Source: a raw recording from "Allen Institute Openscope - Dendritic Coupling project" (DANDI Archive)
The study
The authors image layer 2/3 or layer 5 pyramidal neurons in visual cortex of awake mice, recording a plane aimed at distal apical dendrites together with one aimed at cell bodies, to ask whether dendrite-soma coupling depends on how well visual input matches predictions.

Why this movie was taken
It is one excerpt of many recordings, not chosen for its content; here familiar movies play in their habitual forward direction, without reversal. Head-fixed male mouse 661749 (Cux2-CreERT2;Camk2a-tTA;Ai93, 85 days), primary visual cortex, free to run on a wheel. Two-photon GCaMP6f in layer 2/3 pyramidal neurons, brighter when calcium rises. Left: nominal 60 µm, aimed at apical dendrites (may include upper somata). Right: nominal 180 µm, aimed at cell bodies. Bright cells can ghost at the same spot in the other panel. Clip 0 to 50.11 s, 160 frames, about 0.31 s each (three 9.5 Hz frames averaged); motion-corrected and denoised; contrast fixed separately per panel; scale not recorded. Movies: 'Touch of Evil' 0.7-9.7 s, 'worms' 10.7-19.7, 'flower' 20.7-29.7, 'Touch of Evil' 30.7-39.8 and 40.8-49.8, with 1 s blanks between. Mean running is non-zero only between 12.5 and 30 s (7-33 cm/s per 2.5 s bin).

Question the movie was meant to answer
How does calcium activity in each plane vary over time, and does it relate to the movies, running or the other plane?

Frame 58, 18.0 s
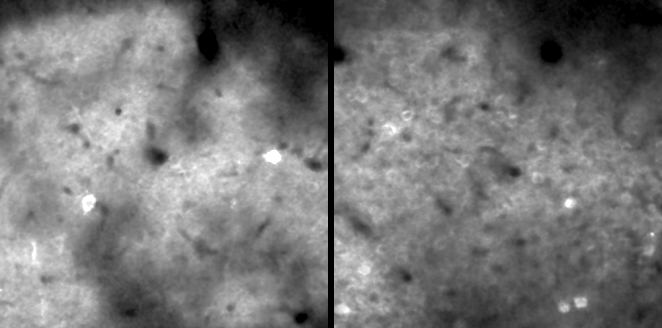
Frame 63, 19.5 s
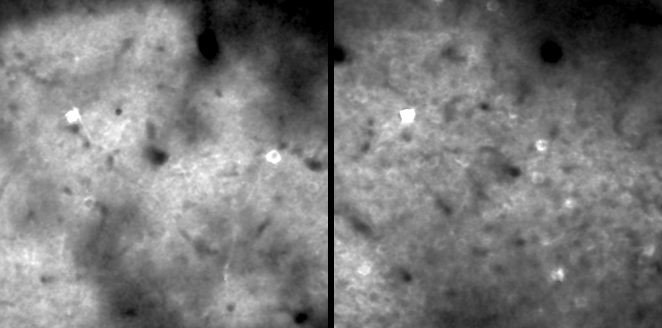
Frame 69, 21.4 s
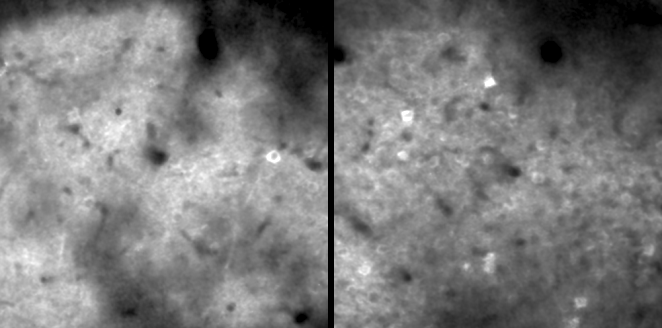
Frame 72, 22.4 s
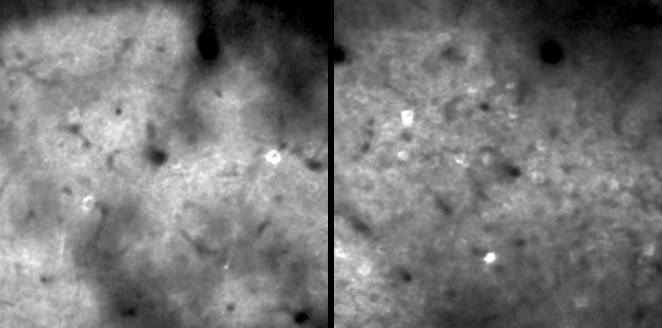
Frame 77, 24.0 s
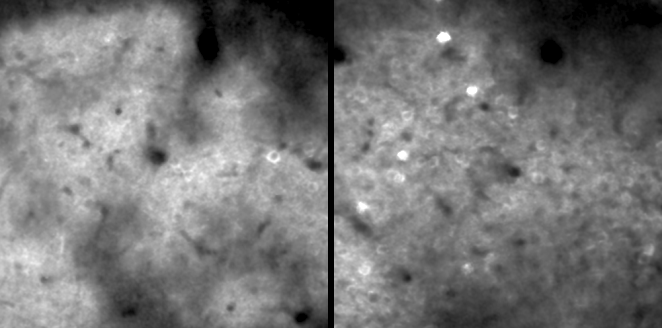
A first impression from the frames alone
One soma fires about 7 to 8 s into four successive films, including films that evoke different sequences. Frames: the same position lights from about 18.0 s (saturated at 18.6 s), from 27.7 s (saturated at 28.4 s), at 38.4 s and weakly at 48.5 s. These are about 7.0 to 7.7 s after film onset, in 'worms', 'flower', the fourth film and the third 'Touch of Evil'. The contact sheet shows no clear transient at 8.5 s, in the first film. Flower and the fourth film appear to share content, but 'worms' and the fifth film recruit other cells, so simple tuning to one image feature does not easily cover all four. Inference: the cell could track elapsed time in the regular roughly 10 s trial cycle, respond to a feature the clips share, or fire with a slow internal period. Its decline from saturated to weak could be loss of running gain, adaptation or focus change. The notes mention the similar delays in pairs but not as a four-cycle pattern.

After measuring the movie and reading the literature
One neuron lights late in every film
One of 109 to 167 detected spots in one mouse's visual cortex brightened about 7.3 to 7.8 seconds into all five film showings (two of them weakly), but these were probably only three different films, so chance or a shared visual feature explains it about as well as any clock.

Tests that would settle this could not be run: the whole-session trace, films of other length or order, and the film frames themselves. What follows rests on one cell, five showings and 50 seconds.

The firing is real. One compact soma in the deep plane brightens by at least 69%, at least 69%, 45% and 16% in films 2 to 5, with half-rise 7.26, 7.35, 7.43 and 7.73 s after onset. A one-frame blip at the same place falls at 7.81 s in film 1 (SNR 7.6 with a compact kernel, a check, but undetected in the plain ROI trace). So it is five of five, two of them weak. The footprint is constant, other cells are not involved and frames are not duplicated. Denoising and three-frame averaging could shift times by about a frame or shape the blip, but not make the larger events.

The meaning is weaker. Population activity shows that films 1 and 5 evoke one sequence, films 3 and 4 another, and film 2 a third, even without this cell and without field edges. The five showings are therefore probably three films, contrary to the record, which labels films 4 and 5 the same. A second recording (15984928) shows such a conflict; a suspected third did not hold up.

The cell is weak in both showings of one film and strong in both of another, which suggests film drive, though the two strongest events also fell during running. The population as a whole does not keep time across films.

Chance is not cleanly excluded or accepted. It is the only one of 109 cleaned peaks aligned in all five showings, with family-wise p of 0.036 to 0.094; other tests gave 0.06 to 0.25. Against my reading, 4 of 109 cells align in at least four films where about one or fewer is expected (p at most 0.004). A shared visual feature or uneven film drive could cause that, as could time tuning.

Elsewhere, no cell aligned in all film identities in the three other-mouse recordings, but few or none there fired in all the films, so this says little. The same cell could not be followed to other days.

The nearest paper, PMC10619982, reports about ten brief preferred film segments per V1 cell, which makes such coincidences likely. Layer 2/3 film responses are known to be precise in time and variable in size (PMC8397750).

Seen: timing, one soma, three population fingerprints. Untested: cause. My odds: chance alignment of film-driven responses 64%, shared feature 20%, trial-phase tuning 12%, internal rhythm 2%, artefact 2%.

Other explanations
1. A visual feature shared by the clips at 7-8 s, such as a similar local edge, motion or cut: about 20%. For: V1 cells are feature-driven, and the excess of four-of-five cells. Against: no population response at that phase in every film. Test needed: the film frames. Not available.
2. Elapsed-time or trial-phase tuning in the 10 s cycle: about 12%. For: five of five within about 0.55 s, corrected p as low as 0.036, and the excess above. Against: no other five-of-five cell (1 of 109), amplitude that varies with film, other corrected p up to 0.25. Test needed: whole-session trace, other clip lengths or orders. Not available.
3. Free-running internal rhythm of about 10 s: about 2%. For: half-rises spaced about 10 s (inferred). Against: the mapped place shows no events in 50 s of Gabors 16 days later; weak, since the cell's presence there is not proved.
4. Artefact (drift, crosstalk, splice, denoising, screen light): about 2%. Against: compact fixed footprint, other cells unaffected, only a weak ghost in the other plane.
Running may scale amplitude but does not set timing: film 4 reached 0.45 with no running. But films 2 and 3, the strongest, are the two with running, so identity and running are partly confounded. Adaptation alone fails because the first showing was weakest.

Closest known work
Nearest: PMC10619982 (opened, passages). V1 neurons have on average 10.4 'movie-fields', short film segments where firing rises, at rest or running. Same: brief responses at fixed film time, several per cell. Differs: does not, in the passages read, ask whether one cell fires at one time in different films. What is left as new is only that single-cell alignment, which is unproven.
PMC8397750 (opened, passages): layer 2/3 V1 responses to a repeated film are sparse episodes, precise in time, unstable in gain across weeks. Differs: one clip, weeks.
PMC10849505 (opened, passages): layer 2/3 V1 sequence learning, temporally specific activity in gray periods, responses shifting toward stimulus locking. Differs: short grating sequences.
PMC7973048 (opened, passages): neutral or aversive conditioning did not produce V1 interval timing, unlike reward. Weighs against learned timing here. Differs: conditioned cues, no films.
PMC13496207 (abstract in search, a check, not opened): ramping in visual cortex during passive stimulation is not predictive.

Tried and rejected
Duplicate or spliced frames: rejected. The clip start and the blank after film 4 share bright cells, yet frames 1 and 127 differ by 4.89; a repeated film before the clip is inferred.
Population time code: rejected.
Following the cell to day 93 (15985216): registration too poor (r 0.41); a peak about 5 px away fires at film starts (0.9, 20.8, 41.0 s), probably another cell.
Label conflict in 15984952: withdrawn after a check. A one-film label shift fits the main movie but not 15984928, so not adopted (inferred).
First detection settings missed the film 1 blip; a smaller kernel found it. At SNR above 6 the coarser method counted no hits at all.
PMC7397750 was opened by a mistyped id and is unrelated.

